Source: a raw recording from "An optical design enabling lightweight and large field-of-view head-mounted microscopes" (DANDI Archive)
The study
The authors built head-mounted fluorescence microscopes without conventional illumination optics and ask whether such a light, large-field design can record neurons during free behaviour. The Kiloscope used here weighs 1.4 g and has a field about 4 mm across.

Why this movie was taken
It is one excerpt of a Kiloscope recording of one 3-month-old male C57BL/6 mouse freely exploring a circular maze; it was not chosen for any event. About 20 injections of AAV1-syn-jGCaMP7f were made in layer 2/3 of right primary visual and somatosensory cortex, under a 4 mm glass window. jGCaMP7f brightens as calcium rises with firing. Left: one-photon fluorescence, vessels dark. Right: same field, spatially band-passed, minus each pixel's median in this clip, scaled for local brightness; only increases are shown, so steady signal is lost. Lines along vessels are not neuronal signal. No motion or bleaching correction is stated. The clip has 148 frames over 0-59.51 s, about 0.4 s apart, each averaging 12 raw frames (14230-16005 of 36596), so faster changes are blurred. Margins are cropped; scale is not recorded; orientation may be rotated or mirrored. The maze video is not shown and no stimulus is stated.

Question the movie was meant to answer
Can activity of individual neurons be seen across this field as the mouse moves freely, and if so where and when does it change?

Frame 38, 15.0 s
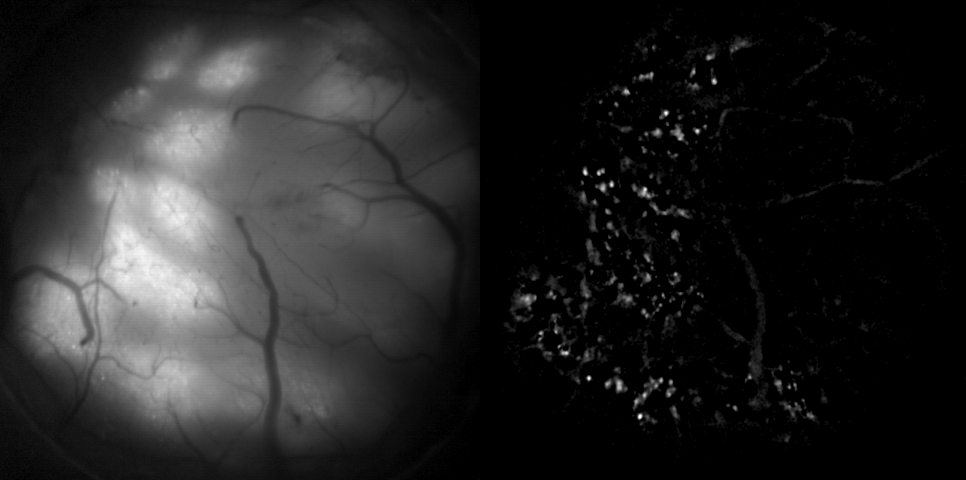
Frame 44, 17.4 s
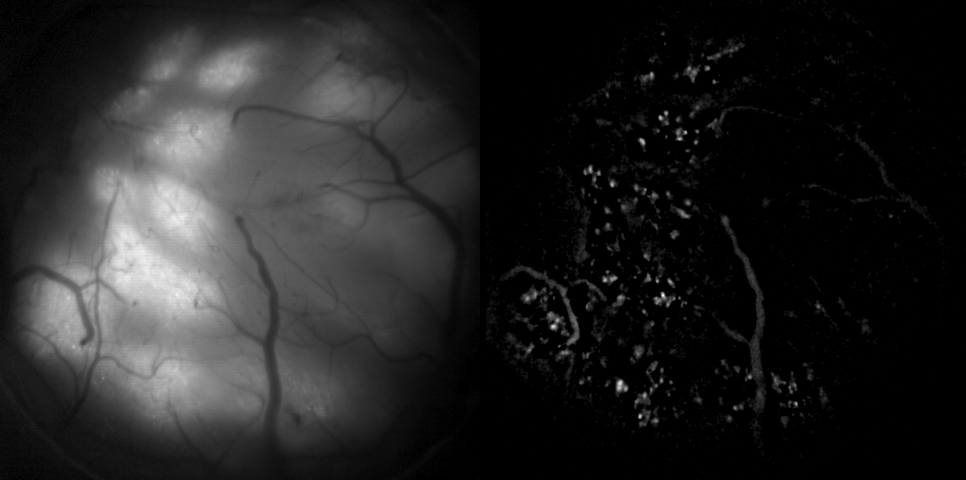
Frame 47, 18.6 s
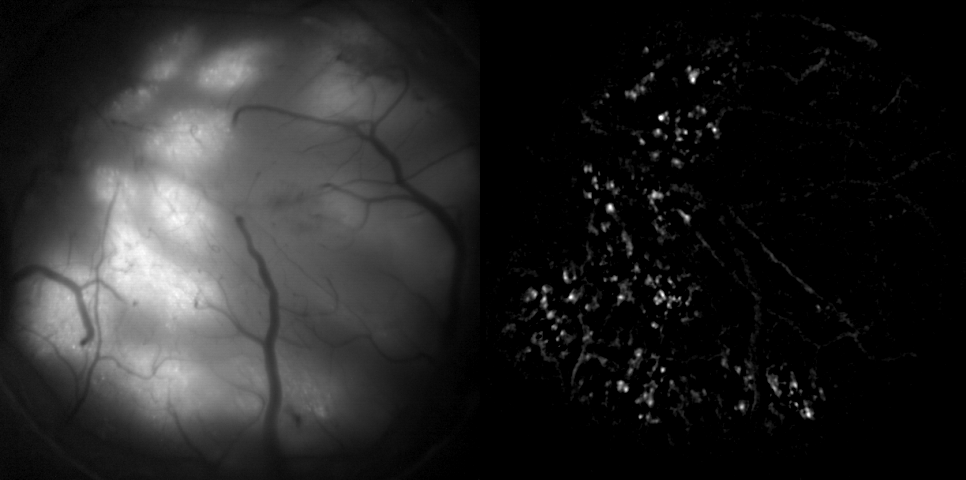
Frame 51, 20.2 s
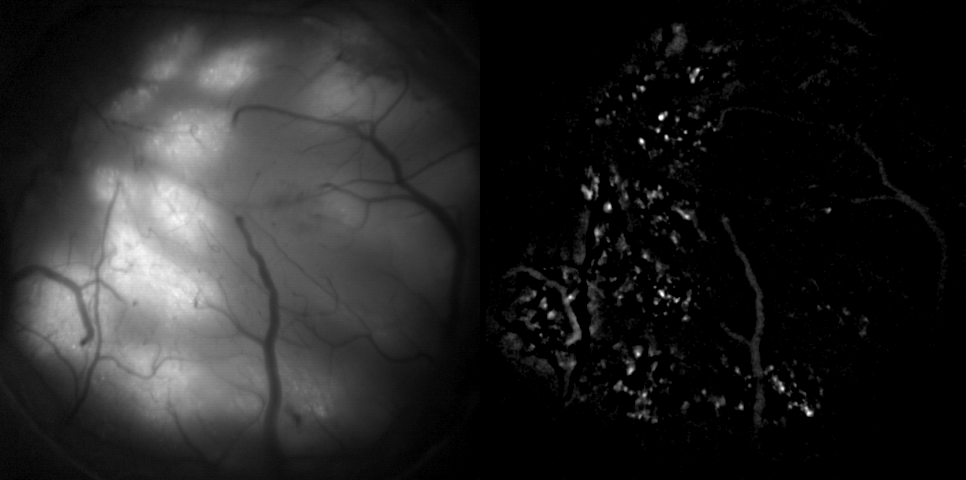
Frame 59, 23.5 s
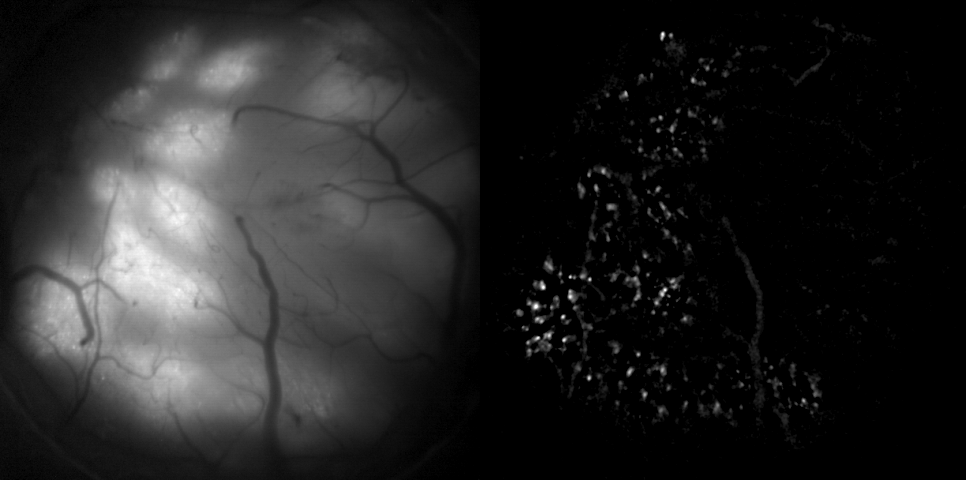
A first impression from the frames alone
Probable arterioles swing in darkness by 10-20% within 1-2 s as one network, while thick veins hold steady. My frame measurements put the thin-vessel tree about 15% darker than usual at 17.4 s, 9% lighter at 18.6 s and about 20% darker at 20.2 s. Similar swings recur through the clip every 2-5 s (13, 25-28, 40, 49-54 and 59 s). Thick vessels keep their relative darkness and nothing shifts sideways. Spontaneous arterial vasomotion is known, but most swings here are somewhat faster than its usual band, and distant branches change together. Locomotion-linked dilation, pressure changes on the cortex from head movement, or small axial focus changes that affect thin vessels more than thick ones are alternatives. A head-mounted one-photon microscope may be reporting arteriole state across the window without a vascular label.

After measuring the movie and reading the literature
Brain arteries pulse together in a roaming mouse
In one minute of recording from one freely exploring mouse, all 11 measured stretches of what appear to be surface brain arteries widened and narrowed together every few seconds across a 4 mm window, while 14 vein-like stretches changed little, and 9 of 15 small image jolts were followed 1.2-2 seconds later by a peak of widening.

Several tests that the cause needs could not be run: no maze video, accelerometer, raw frames, vascular dye or second recording was available. What follows is one mouse for one minute.

In this clip, surface vessels with an arterial branching pattern change calibre every few seconds, and the calcium microscope sees it without a blood label. Fluorescent tissue outlines each vessel as a shadow. The swing reported at 17.4, 18.6 and 20.2 s is real: shadow depth was +21, -4, +33% in the left artery's upper stretch and +28, -26, +27% in a distant oblique vessel, and difference images show one connected tree. Depth varied by 4-20% in 11 of 11 arterial segments and 1-3% in 14 of 14 vein-like ones.

The vessels truly widen. FWHM rose 2-11% in 11 of 11 arterial segments, significantly in 10 of 11, while depth rose too; eight thin veins widened by at most 2.7%, three of them above null. Defocus would widen but shallow the shadow, and artificial blur weakens both classes alike. Veins are not perfectly still: 9 of 14 follow the arteries above chance, but at under 2% per SD against 3-18%. A small shared optical or vascular component therefore exists. Gaussian widths fell in two arterial segments at frame 51.

The network moves nearly in unison: left and right trees correlate at 0.79 (null maximum 0.24) with no resolvable lag. Automatically traced pieces keep their correlation from first half to second (r = 0.89).

Timing hints at cause. Small image jolts precede dilation by 1.6 s (r = 0.45; clean null maximum 0.23), in both halves and 11 of 11 arterial segments. By events, 9 of 15 jolts were followed by an arterial peak (chance 34%), but 8 of 17 peaks had no jolt. Eight of 14 vein segments also showed some motion relation, at scattered lags and signs, and neuron spots did not lead dilation. Jolts as body movement, and active dilation, are inferences. Purely spontaneous vasomotion remains a serious rival.

Frame averaging suppresses heartbeat and most of breathing, so aliasing is unlikely to have made this.

The nearest opened work argues that body motion drives much spontaneous haemodynamics in head-fixed mice; arteriole dilation after locomotion and shadow imaging are known. What is left is the setting: a roaming mouse, a whole arterial tree, a neuronal miniscope. Resting vasomotion is usually described as unsynchronised. The source paper was not read. Global fluorescence falls as arteries dilate (r = -0.49), a practical caution for such recordings.

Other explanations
1. Axial focus (about 4%). A blur of 1 px lowers depth by 9-18% in every clean vessel of both classes, while thin veins vary by 2-3% CV. Defocus widens and shallows; here arteries widen and deepen. Mean thin-vein sigma does not follow arteries (r 0.04, null 0.20). Against this rejection: mean thin-vein depth does, weakly (r 0.27, null 0.19), so a small shared focus, brightness or real vascular component exists; it is several-fold too small.

2. Lateral motion (<3%). At most 0.15 px, registered; zero-lag r -0.07.

3. Intracranial pressure from movement (about 5%). Should be immediate and act on compliant veins (inference). Passive stretch by arterial pressure is not excluded.

4. Blood oxygenation or brighter surrounding tissue (about 5%). Would not give 10 of 11 significant width increases, but could add to depth.

5. Purely spontaneous vasomotion (about 30%). Fits 0.10-0.23 Hz power and the 8 of 17 peaks without a jolt; leaves the 1.6 s lead unexplained.

6. Selection of vessels by behaviour. Segments were chosen after viewing frames 44/47/51; the automatic split-half trace answers this for correlation, only weakly for amplitude.

7. Averaging, projection or excerpting. The 12-frame mean cancels a 10 Hz heartbeat and cuts 2-5 Hz breathing to 0-23% before aliasing to slow frequencies; an aliased breathing pulse would need a several-fold larger true swing and would not explain the movement lead. Single-plane one-photon images sum depth, so width is blurred and underestimated. Left-panel contrast is fixed and the log ratio is scale-free. The excerpt was not chosen for events but is too short to establish a rhythm.

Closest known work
NEAREST: PMC8802326 (opened by passages), review: in head-fixed mice, body motion and fidgeting drive much of the spontaneous haemodynamic signal, and re-analysis of 'vasomotion' found a large movement component. It predicts this result. Left as new: the setting (free exploration), the whole arterial tree at once, and the readout (neuronal calcium miniscope, no vascular label).

PMC7556878 (opened by passages): head-fixed; locomotion dilates pial arterioles, onset 0.59 +/- 0.31 s. Same seconds-scale lag; single dye-filled vessels, two-photon.

PMC11023696 (opened by passages): vessel 'shadow' imaging, nearly phase-locked widespread vasomotion at 0.25 Hz. Same readout idea and synchrony; driven by visual stimulation, not free movement.

PMC12119086 (opened by passages): apparent GFP fluorescence in behaving head-fixed mice tracks vessel cross-section; two-photon.

PMC12361817 (opened by passages): awake speckle imaging; vasomotion strongest in arterial walls, weakest in veins (same), typically unsynchronised across the network (differs).

PMC6327063 (opened by passages): miniature microscope with GCaMP, blood-volume and flow channels; one arteriole and one venule around anaesthesia.

PMC10758391 (opened by passages): photoacoustic fiberscope, artery and vein diameter in freely moving mice at 0.2 Hz; too slow for these swings.

PMC5851777 and PMC10581232 are not in the open collection. Not finding print of this combination rests on a limited search (10 searches).

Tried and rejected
Right panel as a vessel measure: rejected, because its subtractive band-pass makes vein lines follow overall brightness (inference from checks and the processing note).
Travelling wave: no lag beyond about 0.1 s, below the 0.4 s sampling.
Neuron spots leading dilation: no positive lead, r = -0.33. Global fluorescence falls with dilation, r = -0.49 at zero lag, so neuronal proxies are contaminated.
Simple sinusoid: not supported, broad spectrum.
First FWHM: failed in A_left_up and A_left_mid, replaced by the fixed-shoulder width in a check, where A_left_up is still not significant. In a check, v_farc (+3.6%) and V_far_up (+1.0%) also exceeded their nulls, and v_small reversed.
Wider motion null had 3 of 125 shifts reaching 0.45; a check shows all three were shifts (12, 13, 14) whose lag window re-reached the true +4 frame lag. With 116 clean shifts the maximum is 0.23.
Earlier wording 'no vein shares the movement lag' was too strong and is withdrawn.
First oblique path was mis-traced and redrawn. Amplitude by depth in the automatic trace was weak for deep pieces.

